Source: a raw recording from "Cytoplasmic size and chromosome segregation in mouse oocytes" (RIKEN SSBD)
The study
The authors artificially decrease or enlarge the cytoplasm of mouse oocytes, film controls alongside, and ask whether cytoplasmic volume affects the spindle, which lacks centrosomes, and chromosome segregation in meiosis I.

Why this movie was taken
It is one of many raw recordings made to compare oocytes of different cytoplasmic size; nobody chose it for what it shows, and it may be uneventful. Whether this oocyte is halved, doubled or control was not recorded, nor was its stage at the first frame. Left panel: confocal fluorescence, a maximum projection of 11 planes 4 µm apart, so depth is lost. Green (EGFP channel) is probably spindle microtubules and magenta (mCherry channel) probably chromosomes; both are inferred. Right panel: transmitted light, middle plane only. Scale 0.119 µm per pixel, field 53 µm. 199 frames, about 5.03 min apart, 0 to 995 min; 9 are missing and black. Jumps of the whole field are probably the microscope re-centring. Images are smoothed, gamma 0.8, with fixed contrast per channel, so a weak channel can show mostly background; bleaching is uncorrected.

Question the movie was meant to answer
How do the spindle and chromosomes behave over time in an oocyte, and does this depend on cytoplasmic size?

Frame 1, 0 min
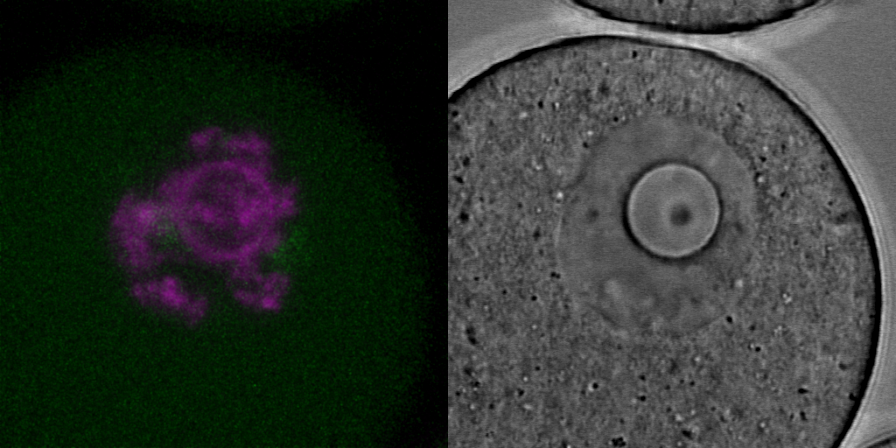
The oocyte is still in prophase I arrest, or only just leaving it: its large nucleus, the germinal vesicle, remains a smooth territory about 23 µm wide that excludes the granular cytoplasm, with an intact round nucleolus. Chromatin, the probable mCherry signal, rings the nucleolus and lies in clumps elsewhere in the nucleus. A chromatin-wrapped nucleolus is, from other work, typical of fully grown, transcriptionally quiet oocytes able to resume meiosis.

The probable microtubule marker is mostly diffuse in the cytoplasm, so no spindle exists. Two faint, brighter patches near the nucleus could be microtubule-organizing centres with short microtubules, but projection hides whether they lie outside the envelope.

In mouse oocytes, CDK1 activation normally dissolves the envelope. Without centrosomes, many acentriolar organizing centres and chromosome-driven nucleation then build a microtubule mass that becomes bipolar over hours. Bivalents align, homologues separate, and actin-dependent spindle migration permits a small polar body. Cytoplasmic volume could alter this by setting the supply of spindle components or diluting nuclear factors and checkpoint signals.

The visible arc of the cell suggests a diameter near 65 µm, but the cell is cropped and this cannot establish whether it was halved, doubled or left alone.

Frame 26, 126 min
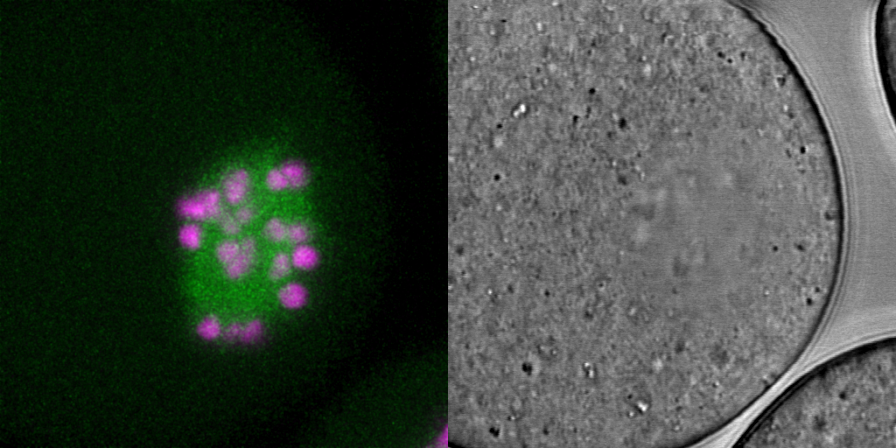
The oocyte has resumed meiosis and is building its spindle from the chromosomes outward. The germinal vesicle was intact at 5 min but its boundary and nucleolus were gone by 10 min, so at time zero the oocyte was already committed or close to it. Chromatin compacted and gathered into a tight cluster, then resolved into separate bodies, probably bivalents, by 60 to 85 min.

Microtubule signal was only a faint patch at 20 min but surrounded the chromosomes by 40 min. It has since grown into a mass roughly 16 by 22 µm, consistent with acentriolar nucleation by organizing centres and chromatin-derived Ran-GTP. As it grew, the bivalents spread apart, many to its edge; those over its middle may lie on its near or far surface. In other mouse oocytes, chromosome arms are pushed outward this way before an equatorial belt forms.

The mass is slightly elongated but has no clear poles or metaphase plate, so this is early prometaphase. Granules remain sparse around it. Cytoplasmic size remains unresolved.

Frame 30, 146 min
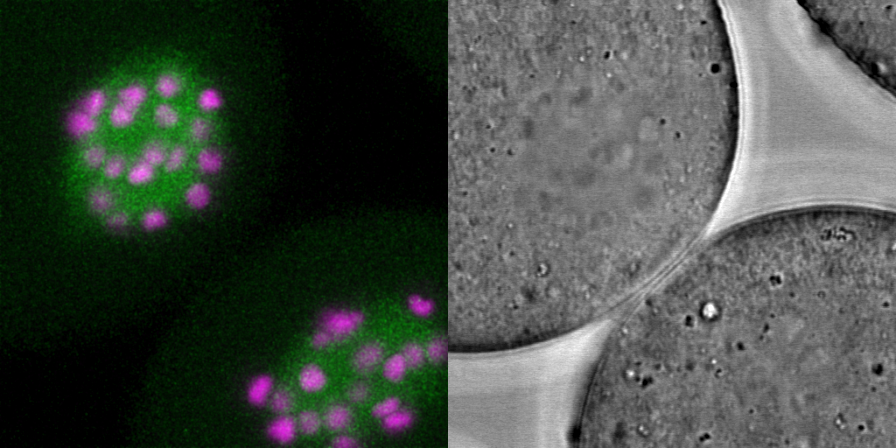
The oocyte is still in early prometaphase, with bivalents moving over an apolar ball of microtubules rather than aligning on a spindle axis. The chromosome-bearing region has rounded from about 17 by 22 µm to roughly 18 by 18 µm, gradually over the interval. The slight elongation noted at 126 min was therefore probably not a committed spindle axis, although rotation toward the viewer could also shorten it in projection.

About 18 bodies can now be separated, close to the 20 bivalents of a mouse oocyte once overlap is allowed for. They are more evenly spaced, and the row crossing the middle is not evidence of a plate. Short-lived lateral attachments and sliding along microtubules probably drive this shuffling; in other mouse oocytes, stable end-on attachments come hours later.

The ball stays about 5–6 µm from the nearest cortex, so it has not clearly migrated. The whole field shift brings in a neighbouring oocyte, also in prometaphase, with chromosomes spread over at least 23 µm.

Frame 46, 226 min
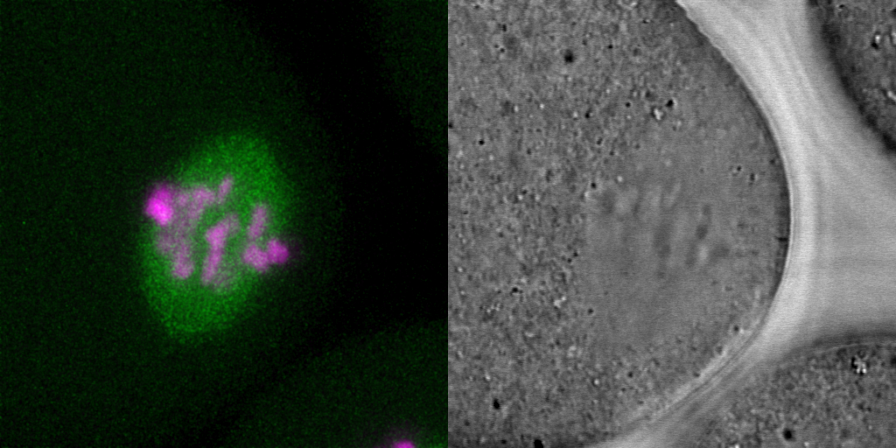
The oocyte has turned its apolar microtubule ball into a bipolar spindle and drawn the bivalents into a broad equatorial belt. Polarity emerged from about 161 min, when a chromosome-free cap of microtubules appeared at one side; caps flanked the chromosomes on both sides by 171 min, and by 201 min the spindle was a barrel about 26 by 15 µm. Growth then stalled, with length near 25 µm now. Kinesin-5 sliding antiparallel microtubules apart and organizing centres sorting to the ends probably drove this; the blunt poles suit a spindle without centrosomes.

Many bivalents have changed from round bodies into rods along the spindle axis, suggesting that opposing poles now pull their homologues. They still span about 12 µm along that axis, and the brightest lie at the belt's edges, so this is late prometaphase, not a tight metaphase plate.

The spindle lies roughly parallel to the nearest cortex, about 6 µm away, with no clear migration. The neighbour's bivalents were still scattered at 186 min, so it probably lags.

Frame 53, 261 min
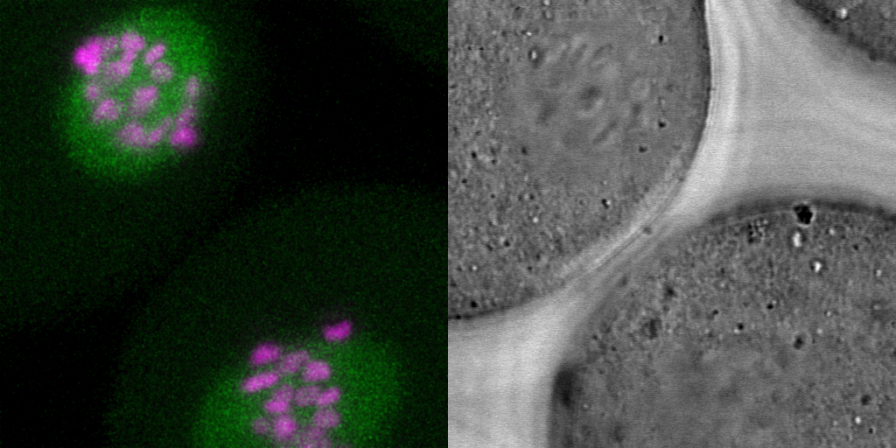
The spindle has probably tipped toward the viewer, so we now see its chromosome belt partly end-on. Its outline shortens from about 26 by 15 µm to roughly 20 by 17 µm, mostly after 241 min, while the axial bivalent rods become round or oval bodies around a chromosome-poor, microtubule-filled centre. The two bright clumps at the belt's edges stay about 15 µm apart, as expected if the spindle pivots about the line joining them. True shortening with loss of alignment is possible but fits the ring less well.

The ring suggests that many bivalents still lie around the spindle's surface; in other mouse oocytes, such a prometaphase belt precedes stable end-on attachment. Actin or cytoplasmic flow may turn an unanchored spindle, but neither is visible here. The nearest cortex remains 5–6 µm away, so no in-plane migration appears, and the homologues have not separated.

The neighbour now has microtubules on both sides of its bivalents, indicating a bipolar spindle, with one bivalent outside the main group.

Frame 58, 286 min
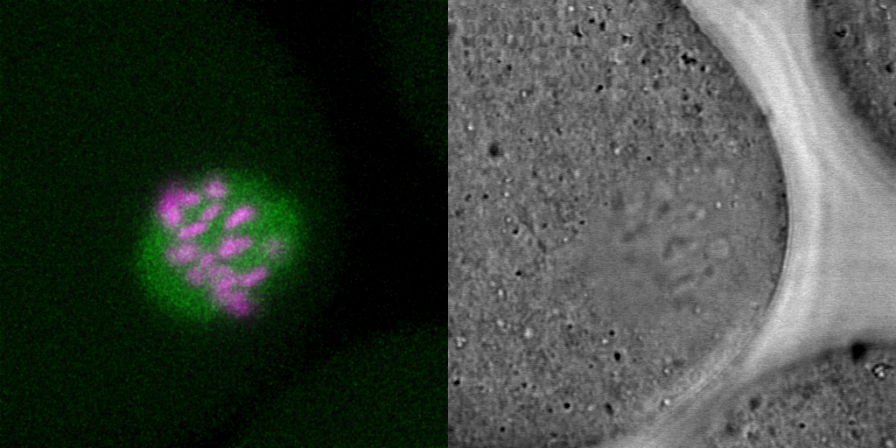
The spindle appears to be rocking back toward the viewing plane, so its bivalents are seen lengthwise again. Round at 266 min, many elongate gradually and by 281 min are parallel rods, the largest about 4 µm long, lying across a belt still about 15 µm wide. Chromosome-free microtubule caps again flank the belt. This reversal supports the earlier tilt over a collapsed spindle, although the outline is only about 21 µm long, so some tilt probably remains.

The rods' common orientation suggests opposing poles pull their homologues while chiasmata hold them together. Rising tension could also lengthen them, but similar rods at 226 min make rotation the simpler explanation. The bivalents remain staggered along the axis, so this is still late prometaphase, without segregation. The nearest cortex stays about 4–5 µm away, so the spindle is turning more than migrating.

In the neighbour, the stray bivalent approached the group and was no longer separate by 271 min; it may have congressed, or spindle rotation may overlay it.

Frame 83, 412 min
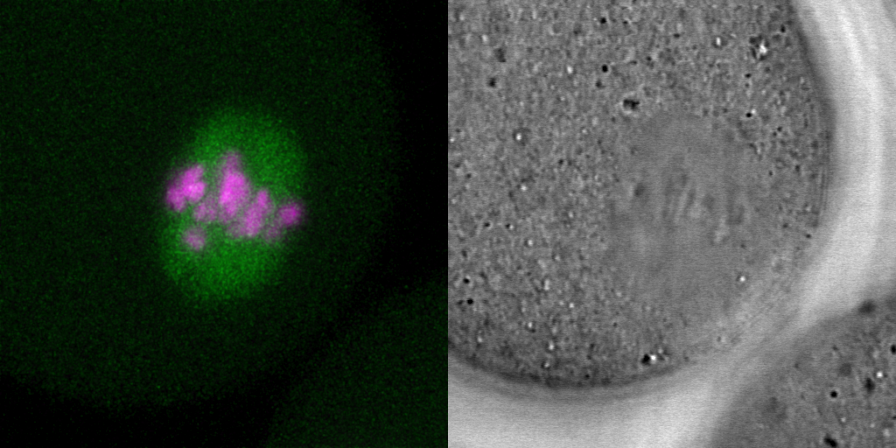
The bivalents are gathering toward the spindle equator, while the spindle itself keeps turning. At 327–332 min it lay obliquely, its central bivalents seen as short parallel rods. By 352 min the same chromosomes formed a side-on belt about 8 µm thick, with microtubule caps on both sides, tighter than the 12 µm seen at 226 min. The spindle then swung nearly pole-on at 372–387 min, with close to 20 bodies, the mouse complement of bivalents, dotted over a microtubule disc about 17 µm across. It is now side-on along a different axis, about 23 µm long. This sequence strongly supports rotation over collapse. Rolling of the whole oocyte could also contribute.

Chromokinesins and maturing kinetochore attachments probably drive alignment. It looks incomplete: the belt is slanted and staggered, and one bivalent lies toward one pole from 392 to 412 min. Tilt may exaggerate this, but a misaligned bivalent would be at risk of missegregation.

Homologues remain joined. The spindle is about 8 µm from the nearest visible cortex, so it shows no approach to it.

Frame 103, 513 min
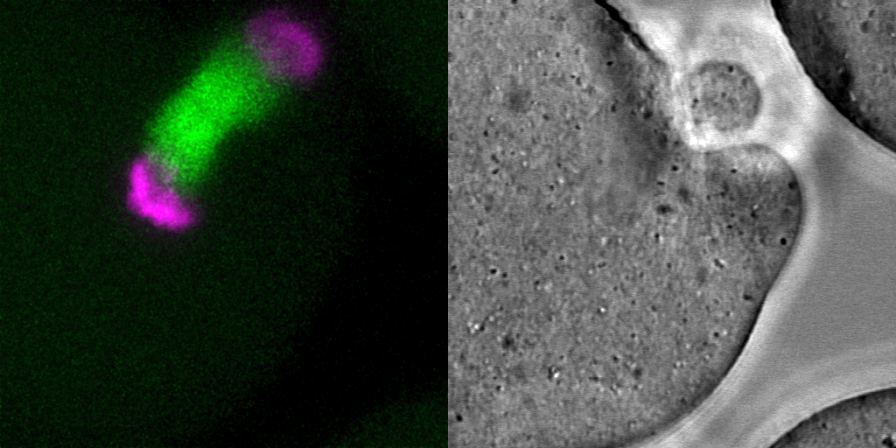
The oocyte has completed alignment, separated its homologues and begun extruding a polar body. At 427 min the bivalents form a compact equatorial belt of axial rods, and the earlier poleward one is no longer distinct, so it probably congressed. The spindle keeps turning while its gap to the nearest visible cortex closes from about 8 µm to 2–3 µm at 448–458 min, reopens to about 7 µm at 473 min and is 2 µm again by 488 min. Actin-driven migration is likely, but actin is unlabelled and rolling could explain part of this.

Anaphase starts between 488 and 493 min, when about 20 bivalents become more numerous, smaller and dimmer bodies spread over about 19 µm. APC/C activation and separase cleavage of arm cohesin normally trigger this step. A cortical protrusion appears by 498 min; in other mouse oocytes, CDK1 inactivation at anaphase starts actin-driven migration that pushes the cortex out (PMC6168559).

By 513 min two compact masses lie about 23 µm apart, with no chromosome visibly left between them, although equal numbers cannot be verified. Microtubules have condensed into a brighter, narrower, bent midzone, probably through antiparallel bundling. One set remains in the oocyte; the other projects beyond its middle-plane outline, probably in a polar body above or below that plane. Which protrusion holds it is unclear.

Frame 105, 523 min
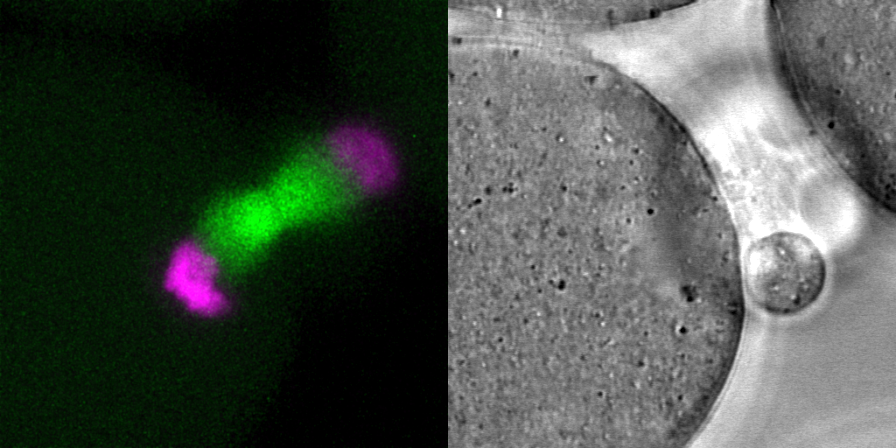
The oocyte is dividing around its anaphase spindle: a cleavage neck is probably squeezing the midzone between the polar body and the oocyte. The microtubule bundle was about 7 µm wide at its narrowest. By 518 min it has a waist, and by 523 min it is only about 5 µm wide there, level with the oocyte's middle-plane edge. That position suits an actomyosin ring, unlabelled here, but abscission is not shown because microtubules still cross the waist.

The chromosome sets part only slightly, from about 23.5 to 24.5 µm, and the spindle straightens, so most separation is done. The outer set lies beyond the oocyte edge, blurred and dim probably because of depth, which prevents comparing DNA amounts.

The large cortical bulge is gone by 518 min, either retracted or out of plane. The 9 µm sphere beside the oocyte lies about 13 µm from the outer chromosomes, so it is probably a cytoplasmic fragment or bleb. The true polar body is more likely the defocused shape nearby.

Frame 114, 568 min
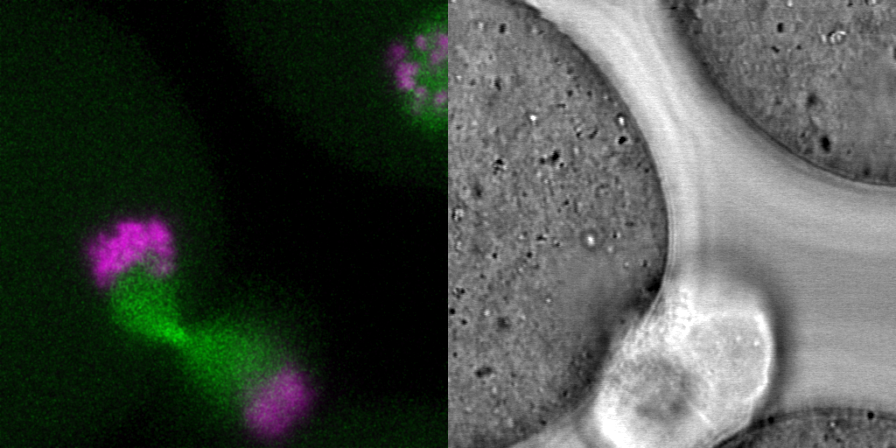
The oocyte has pinched its anaphase midzone to a narrow stalk, so telophase I is well advanced but abscission is not shown. The microtubule waist narrows from about 5 µm to 3 µm by 548–553 min and to roughly 2 µm by 568 min, staying at the boundary between oocyte and polar body. An actomyosin ring, unlabelled, probably squeezes it toward the limit set by the bundled microtubules, which still cross at 568 min.

The defocused shape noted earlier is confirmed as the polar body: it rounds to about 20–25 µm and contains the outer chromosomes. The earlier 9 µm sphere probably persists as the dark defocused disc overlapping it. The spindle and polar body swing together along the oocyte's edge, suggesting that the whole cell rolls. Rolling could also explain why the chromosome separation peaks near 29 µm at 553 min, then falls to about 25 µm.

The retained chromosomes stay compact and lumpy, cupped toward the midzone, with no nucleus forming. A second neighbouring oocyte, not the one seen in prometaphase earlier, now shows part of its chromosomes as separate bodies around microtubules, without anaphase.

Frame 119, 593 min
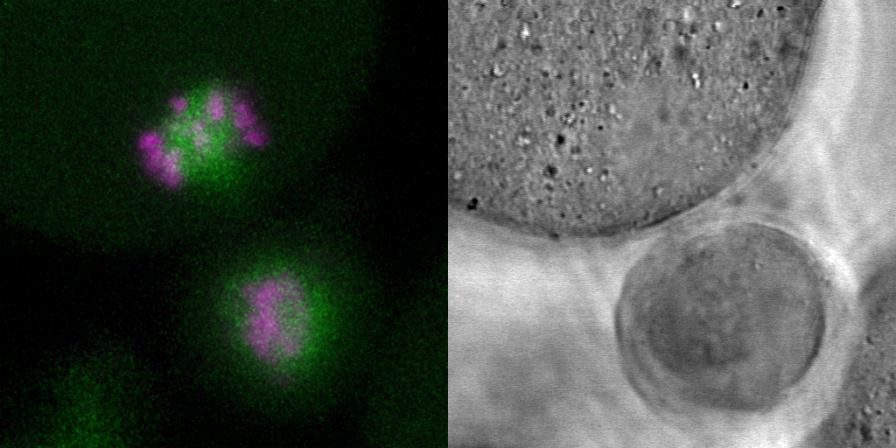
The oocyte is leaving telophase I and appears to be entering meiosis II directly, dismantling the midzone and building microtubules around its retained chromosomes. Those chromosomes stay cupped and packed until 573 min, then loosen into separate bodies by 578–583 min and spread from about 11 to 15 µm. No nucleus forms, as in other mammalian oocytes, which enter meiosis II without an interphase (PMC4418673); CDK1 probably rises again before chromatin can decondense.

The microtubule stalk thins to a fading tip by 578–583 min and is gone from 588 min. The chromosome sets remain about 24 µm apart, so tilt alone would not explain the gap; the bridge has probably broken or disassembled, although membrane abscission is unproven. Microtubules now fill the space among the retained chromosomes, without clear poles or a plate, so this is probably early meiosis II spindle assembly.

The polar body, now in focus, is about 24 µm across and holds a compact chromosome mass in a microtubule haze, so its chromosomes have not yet loosened as the oocyte's have. The 9 µm sphere is not resolved in this focal plane.

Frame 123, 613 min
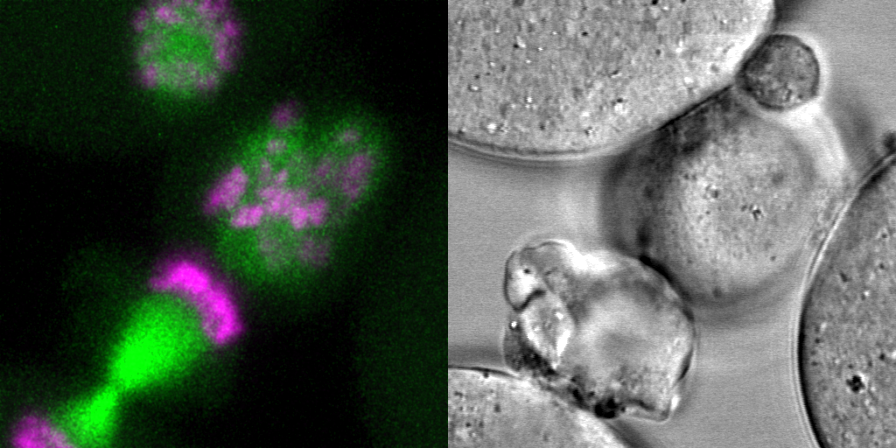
The oocyte is assembling its meiosis II spindle: by 613 min the retained chromosomes have moved apart around a microtubule ball about 12 µm across, without a plate or settled poles. Its polar body lags slightly. The chromosomes there are still a compact mass at 599 min, then loosen into a dim, elongated band of bodies within microtubules, again with no nucleus visible.

A second chromosome-bearing sphere comes into depth below the polar body and overlaps it, so the joint chromosome area from 609 min is more than twice that of one set. By 613 min this sphere's chromosomes form a belt flanked by microtubule caps, with a body near one pole. A polar body whose chromosomes were compact 10–15 min earlier could hardly have built that, so the sphere is probably a polar body extruded earlier by another oocyte, although its parent is not seen.

The same focus shift reveals a DNA-free 9 µm sphere against the oocyte, which fits a cytoplasmic fragment.

A third oocyte enters view already in telophase I: a compact chromosome cap lies in an irregular polar body, joined by a dense, waisted midzone. It is probably neither earlier neighbour, since they lie on other sides, and its anaphase onset was not seen.

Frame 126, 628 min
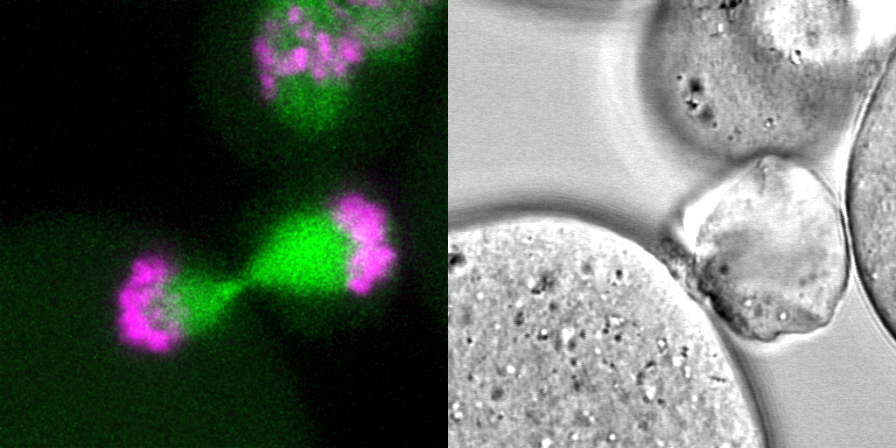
The third oocyte, whose division now fills the field, is finishing telophase I by constricting its midzone almost to a thread. The microtubule waist thins from nearly 3 µm to less than 2 µm, exactly where the polar body meets the oocyte, as expected if an actomyosin ring, unlabelled here, compacts the bundle. A fine link still seems to cross, so abscission is not shown. The polar body loses its folded lobe and rounds to about 20–22 µm, probably as cortical contractility settles.

The oocyte's own chromosome set is now fully in view, about 26–28 µm from the polar body's, with no chromosome visibly left between them. Both sets stay compact and cupped toward the midzone, but by 628 min look lumpier. Microtubules dim in the oocyte half first, perhaps early disassembly, although rolling and depth could contribute.

The two overlapping bodies now part. The first oocyte's polar body, defocused against its oocyte, holds a dim, elongated chromosome band in microtubules, without clear poles. The deeper sphere carries a clear bipolar spindle: a chromosome belt between two microtubule caps, with one or two bodies near a pole at 623 min.

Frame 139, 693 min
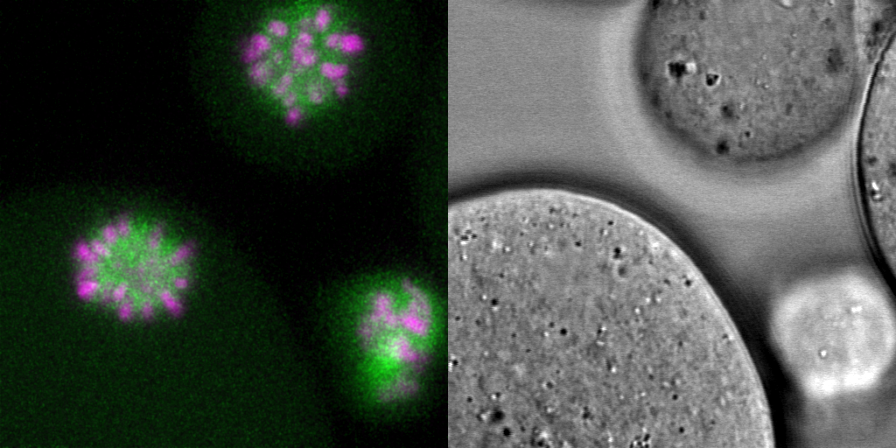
The third oocyte has lost its microtubule connection to the polar body and moved straight into rebuilding a spindle, which fits CDK1 rising again without an interphase nucleus. The stalk disappears by 638 min, as the retained chromosomes loosen first in the oocyte; by 648 min they surround a new microtubule ball. They form a rosette about 14 µm wide by 693 min, either an apolar prometaphase ball or a bipolar meiosis II spindle seen pole-on.

Its polar body keeps a pointed midzone remnant until 638–648 min, then its chromosomes scatter within microtubules, without a clear plate. Its surface crumples, possibly through cortical contraction or water loss, and between 683 and 693 min it shifts along the oocyte. Abscission is likely but unproven.

The first oocyte's polar body has left view. The separate sphere shows its bipolar spindle side-on at 638–648 min, about 19 µm long, with one body 9–10 µm from the belt near one pole. From 659 min the spindle is nearly pole-on, showing roughly 20 bodies, probably dyads, over a round disc, and the polar body-like outlier is hidden in projection. Neither the sphere nor the third oocyte's polar body shows anaphase.

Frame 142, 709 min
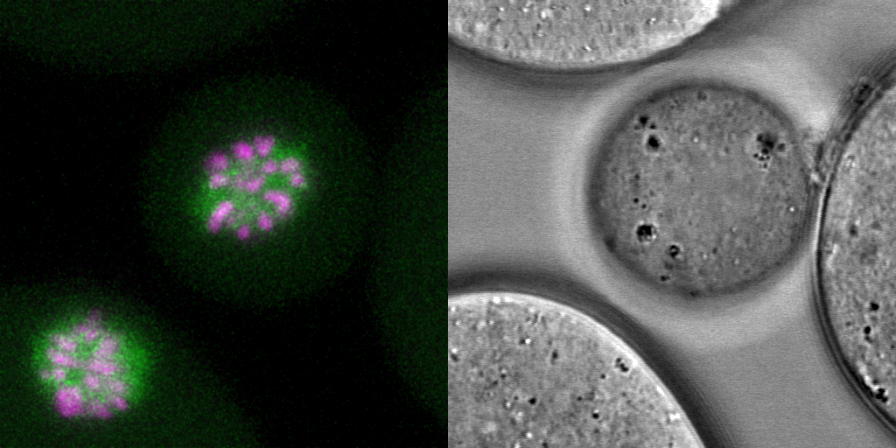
The meiosis II-like assemblies in the third oocyte and in the separate sphere, probably another oocyte's polar body, persist without anaphase, and what changes is mostly their orientation. In the sphere, bodies spread over a disc about 14 µm wide at 693 min occupy about 12 µm by 709 min. Several now look like bent rods up to 4 µm long, and microtubules protrude on two opposite sides. This fits its bipolar spindle, clear at 648 min, tipping from pole-on toward oblique, with some dyads seen lengthwise, though neighbouring dyads may overlap to mimic rods.

The sphere, now wholly in view, is about 26 µm across, and its spindle sits near its centre. The third oocyte's assembly instead lies roughly 2 µm from the middle-plane cortex. In other mouse oocytes actin holds the meiosis II spindle there.

In the third oocyte, the rim-weighted rosette fills in, and by 709 min microtubules extend past the chromosomes, mainly on one side. Tilting of a bipolar spindle is possible, but a second pole is not clear, so an apolar ball is not excluded.

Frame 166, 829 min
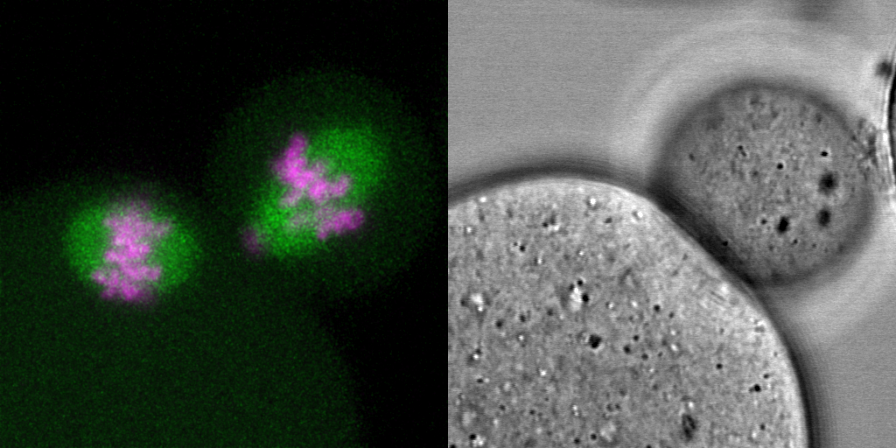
Both the third oocyte and the separate sphere, probably another oocyte's polar body, now show bipolar meiosis II-like spindles, which settles the earlier doubt about the oocyte. Its rosette is again nearly pole-on from 749 to about 800 min, roughly 14 µm wide, then tips from 810 min. By 829 min the dyads form a belt roughly 7 µm thick, with microtubule caps on both sides of a spindle about 17 µm long. An apolar ball could have become bipolar in this time, but the earlier rosette and tilted views fit a turning spindle better. Lying roughly parallel to the cortex and 2–3 µm from it, the spindle resembles the metaphase II arrest that EMI2 maintains in other vertebrate oocytes (PMC11811201).

The sphere's spindle is side-on again from 729 min, about 20 µm long by 829 min, and has swung substantially. One chromosome body, probably a dyad, lies 8–10 µm from the belt near one pole, as at 638–648 min, suggesting lasting failure to congress. The belt remains irregular, and neither spindle enters anaphase. This uncongressed body could missegregate if division resumed.

